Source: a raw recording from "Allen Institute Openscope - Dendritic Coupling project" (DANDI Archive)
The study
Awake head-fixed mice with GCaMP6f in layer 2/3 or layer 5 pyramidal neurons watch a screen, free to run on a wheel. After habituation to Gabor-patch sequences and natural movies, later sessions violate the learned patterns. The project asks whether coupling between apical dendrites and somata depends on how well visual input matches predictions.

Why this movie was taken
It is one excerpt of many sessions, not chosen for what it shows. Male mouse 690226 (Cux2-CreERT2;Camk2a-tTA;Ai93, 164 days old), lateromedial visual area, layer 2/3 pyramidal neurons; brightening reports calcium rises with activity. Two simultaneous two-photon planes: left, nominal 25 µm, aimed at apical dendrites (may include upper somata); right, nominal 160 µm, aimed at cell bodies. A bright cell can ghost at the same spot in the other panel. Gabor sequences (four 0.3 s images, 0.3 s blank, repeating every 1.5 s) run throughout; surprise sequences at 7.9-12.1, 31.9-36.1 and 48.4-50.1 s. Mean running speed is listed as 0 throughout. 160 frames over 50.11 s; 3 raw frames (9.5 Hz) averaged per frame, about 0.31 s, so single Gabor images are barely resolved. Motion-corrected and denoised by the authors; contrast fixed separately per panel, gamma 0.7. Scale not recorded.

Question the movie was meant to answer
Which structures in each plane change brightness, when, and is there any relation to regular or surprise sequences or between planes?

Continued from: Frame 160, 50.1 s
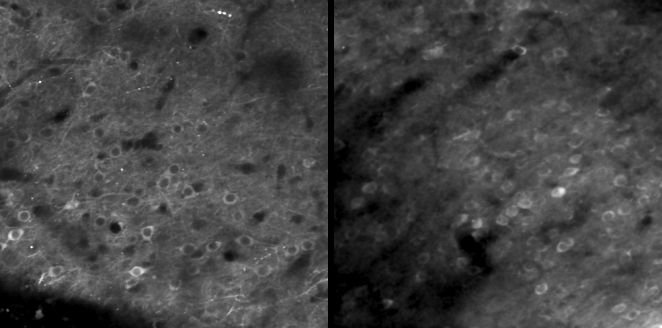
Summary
Layer 2/3 pyramidal neurons combine basal input with feedback arriving on apical dendrites. Their spikes, and sometimes local dendritic events, admit calcium that brightens GCaMP6f. In recordings from this mouse line, population imaging misses most single spikes (PMC8060029), so the bright events here probably report several spikes each. In this stationary mouse, activity stayed sparse and passed from cell to cell throughout. A shallow soma bright at 0 s dimmed to a ring by about 3 s, a thick branched dendrite saturated at 5.0 s and another shallow soma by 5.4 s. Deep somata fired strongly at 6.6 s, before any surprise, then at 8.8-11.7 s during the first surprise block. Regular sequences brought comparable events at 14.2-19.5 s and 24.6-28.4 s. The second block contained new deep firing at 32.1-33.4 s and 35.3-36.2 s, and handovers continued at 37.8-46.3 s. After the third surprise began at 48.4 s, few cells joined in. The same few shallow dendrites recurred: a long one at 0.9, 9.1, 24.3, 29.3, 32.8, 35.3 and 40.7 s, the thick tree at 5.0, 11.0 and 41.6 s, and a thinner tree at 6.3, 27.1, 29.0, 31.2, 40.0 and 49.8 s. Thin processes often lost their signal before somata, probably because they clear calcium faster.

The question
The movie answers this partly. It clearly shows somata, dendrites and probable axons changing in the shallow plane, and somata, with some processes, in the deep plane. It shows no clear relation to sequence type. Deep onsets came at about 4.0 per second during surprise and 4.8 during regular sequences, and shallow ones at 5.8 and 4.3, a difference no larger than shifting the surprise times often gives. In the same mouse 22 days earlier, deep onsets were as frequent on a blank screen as during regular sequences (about 3.9 per second), so much of this activity may be ongoing rather than stimulus-driven. The long dendrite's three strongest events all fell in surprise blocks, a hint picked out of many structures and not established. A small selective group or responses to single images remain possible.

Coupling between planes is also unresolved. Deep somata beneath the long dendrite coincided with it at 24.6, 35.3 and 40.7 s, but the soma differed each time and stayed quiet at most of its other events, and no deep cell followed any recurring dendrite better than chance. Their somata probably lie outside both planes, since in layer 5 neurons tuft events almost always accompany somatic ones (PMC6974354). Deep rings matching flaring shallow somata, and a streak under the thick tree, are probably ghosts.

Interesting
1. Close neighbours often fired at different times (20.8 and 21.7 s; 39.7 and 41.0 s). They may receive different inputs or prefer different images. The staggering is clear; its cause is a guess. Averaging each cell over many repeats of each Gabor image, with faster imaging, would separate image preference from spontaneous firing.

2. Beaded strands brightened in the shallow plane (19.5, 33.1-34.7, 41.3-42.2 s), without an obvious matching deep soma. They could be axons of labelled pyramidal neurons, local or from another area, so this plane may mix presynaptic with dendritic signals. I am fairly confident about axons and unsure of their source. Bouton staining in matched tissue, or axon-targeted GCaMP in candidate source areas, would test this.

3. One deep soma looked filled from 0 to 50.1 s, varying by only a few percent while others cycled. It may express much indicator or have it in its nucleus, which in other cortical neurons builds up over weeks of expression and goes with weaker responses (PMC9699699); sustained firing is less likely. I am moderately confident about the first two explanations. Targeted electrical recording and later histology for nuclear GCaMP would distinguish these.

